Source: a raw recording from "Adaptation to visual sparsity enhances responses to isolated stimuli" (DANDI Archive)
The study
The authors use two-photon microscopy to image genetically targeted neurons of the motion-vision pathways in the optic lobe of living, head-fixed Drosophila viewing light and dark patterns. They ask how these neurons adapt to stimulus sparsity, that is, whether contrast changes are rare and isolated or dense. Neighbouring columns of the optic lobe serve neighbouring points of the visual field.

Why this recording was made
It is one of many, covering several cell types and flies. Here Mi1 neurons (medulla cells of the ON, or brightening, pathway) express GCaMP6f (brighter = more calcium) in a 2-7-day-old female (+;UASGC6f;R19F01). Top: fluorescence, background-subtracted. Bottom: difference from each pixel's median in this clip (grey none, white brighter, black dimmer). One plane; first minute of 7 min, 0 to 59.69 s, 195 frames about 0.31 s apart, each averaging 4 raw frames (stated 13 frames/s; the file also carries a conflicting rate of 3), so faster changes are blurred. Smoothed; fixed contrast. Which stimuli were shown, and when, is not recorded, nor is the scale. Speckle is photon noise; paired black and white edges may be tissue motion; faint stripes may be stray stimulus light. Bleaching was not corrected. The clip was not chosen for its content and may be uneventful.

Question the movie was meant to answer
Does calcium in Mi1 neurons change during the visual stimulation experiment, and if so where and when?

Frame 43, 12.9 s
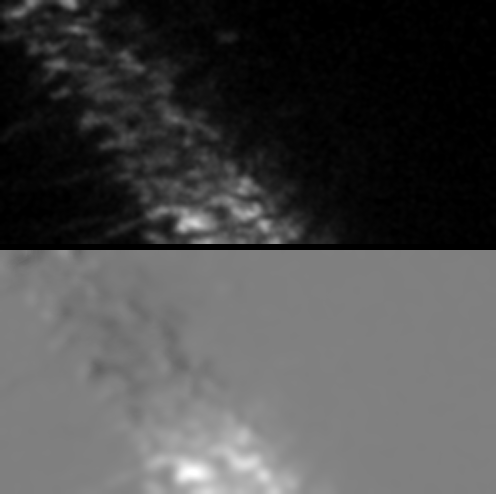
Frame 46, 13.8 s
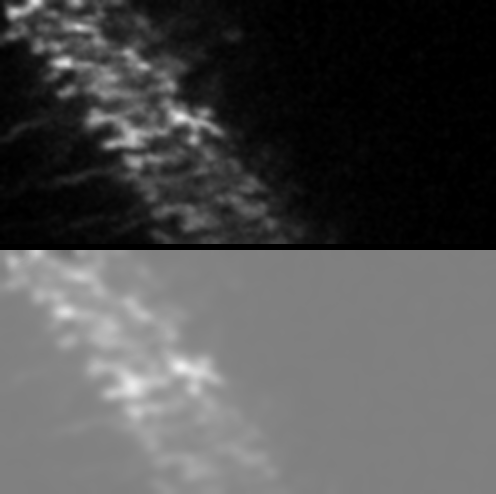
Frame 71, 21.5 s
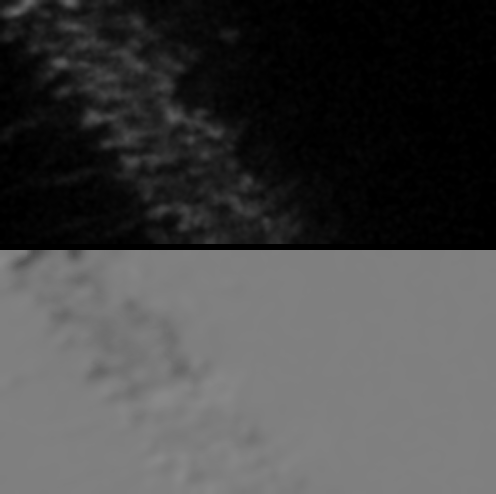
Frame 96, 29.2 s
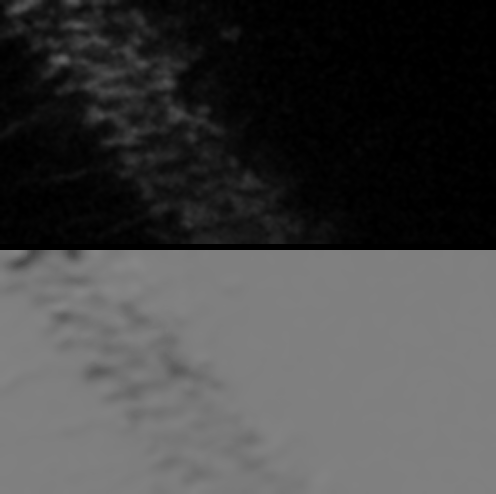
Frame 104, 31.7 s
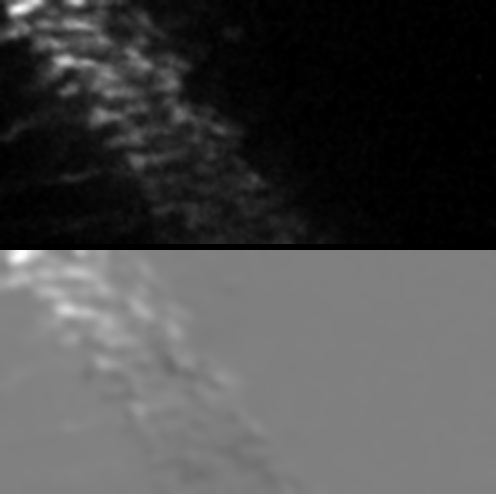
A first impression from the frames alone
Row-wide sweeps form a four-step cycle of about 24.3 s with reversing column order. The frames show row-wide rises about every 6 s. The lower columns lead at 12.9 and 37.2 s, and the upper columns lead at 31.7 and 56.0 s. Patterns match about 79 frames apart. A fixed latency gradient across columns cannot reverse its order. Inference: bright edges or bars crossed the view in several directions in turn, releasing Mi1 cells from L1 inhibition. The background gives no stimulus timing, so this would recover a hidden stimulus schedule from the cells alone.

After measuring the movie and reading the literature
Fly visual columns light up in alternating order
In one fly, a row of visual neurons brightened nine times, about every six seconds, beginning alternately from one end and the other, as expected if something moved back and forth across the fly's view.

The checks that would settle this, the remaining six minutes and the stimulus log, are not available. The four-step claim is also mixed: timing maps rank it fourth of thirty groupings, strength maps first. What follows concerns one recording from one fly.

Mi1 cells repeat once per column of the fly medulla, and neighbouring columns view neighbouring points. Something bright moving across the view should light the row in sequence, and reverse the sequence when it returns.

After a nearly simultaneous jump at 4.3 s, the row brightens nine times, about every 6.1 s. The end that leads alternates in nine of nine events, and both halves of the band's width agree in all nine. The spread is 0.33-0.68 s, one or two displayed frames. I therefore simulated simultaneous events through the four-frame averaging. They gave spread within about 0.2 s in 95% of runs, and all nine real events lie outside it; simulated sweeps were recovered correctly. Averaging and noise can produce order in a single event (one extreme run reached a correlation of 0.81), but not easily nine strict alternations. The 49.8 s event is weak, with a correlation of 0.48, and the upper third of the row opposes the order at 7.2 and 19.6 s.

A fixed delay across columns cannot reverse. Image shifts, saturation, duplicate frames and scan timing do not explain it. Intervals alternate between about 5.8 and 6.4 s, as opposite sweeps past off-centre columns would give (inference). Spans differ by direction, which a single constant speed does not predict.

Order alone repeats every two steps. The 79-frame repeat rests on response strength and whole-pattern correlation, with two or three examples of each step.

In three other first-minute clips (Mi1, Tm2, Tm1), 12 of 16 late events show reversing order with the same signs at nearly shared times; I grouped these after seeing them, and four events do not fit. Three of nineteen earlier pulses also had spans near 0.4 s. Two mid-recording clips showed no alternation, and the 6.1 s schedule was in none of five.

The best reading is an imposed moving edge or bar. Order reversal is seen; the stimulus, its bright polarity and release from L1 inhibition are inferred. The record holds only an abstract, and the paper could not be found. The nearest paper opened shows Mi1 light-onset responses and moving-edge responses of neighbouring ON cells. Only the recovered timetable is left as new.

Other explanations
Two-condition back-and-forth cycle of about 12.2 s with amplitude changes from adaptation or state: about 28%. For: order repeats every two steps and latency maps rank four-step 4 of 30. Against: amplitude maps (1 of 30) and the lag-79 peak.

Full-field flashes with a fixed latency gradient: about 2%. Against: order reverses in 8 of 8 successive pairs; the 4.3 s event has a span of only 0.07 s.

Flashes plus estimator noise: about 2%. For: a simulated simultaneous event reached |rho| 0.81 once in 400, and three real 2-s pulses in other clips had spans of 0.40-0.43 s. Against: all nine spans outside the null interval, with strict alternation.

Spontaneous travelling activity: about 3%. Against: regular timing, and shared clock times in three other flies.

Tissue motion, raster timing or splicing: about 1%. A 13 Hz raster offsets rows by at most about 77 ms in one fixed direction; median rises are 1.3-3.6 times baseline.

Drifting grating: under 5%. Against: one transient of 2-3 frames per passage.

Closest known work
Nearest opened: PMC13211874 (passages). Same: Mi1-GCaMP6f responds transiently to full-field light onset, and neighbouring ON cells C2/C3 respond to ON edges moving in eight directions without direction preference. Differs: the passages read show no row-wide activation order. What is left as new: only the recovered timetable of this recording.

PMC8371135 (opened, passages): ON and OFF bars map localised receptive fields of columnar Tm9 cells. Same: such fields predict sequential activation. Differs: cell type and stimulus.

PMC6823504 (opened, passages): two-photon imaging of Mi1 at about 13 Hz, timing depends on scan position, L1 input inverted by Mi1. Differs: voltage and glutamate reporters, stochastic stimulus, no sweeps.

PMC5582866 (not opened; opening text only): T4/T5 tuning to four cardinal directions. Differs: downstream cells.

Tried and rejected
Fixed latency gradient, image shift, saturation and duplicate frames as causes. Averaging and estimator noise, by simulation. Between-sweep patterns hardly repeat at lag 79 (0.09; lag 105 gives 0.13), so local events between sweeps are not shown to follow the cycle. No ordered post-sweep dimming was found as a sign of dark edges. The period was sought in five other movies and not found, and sweep order was sought in two mid-recording clips without alternation. Searches for the paper or a standard probe stimulus found nothing usable.

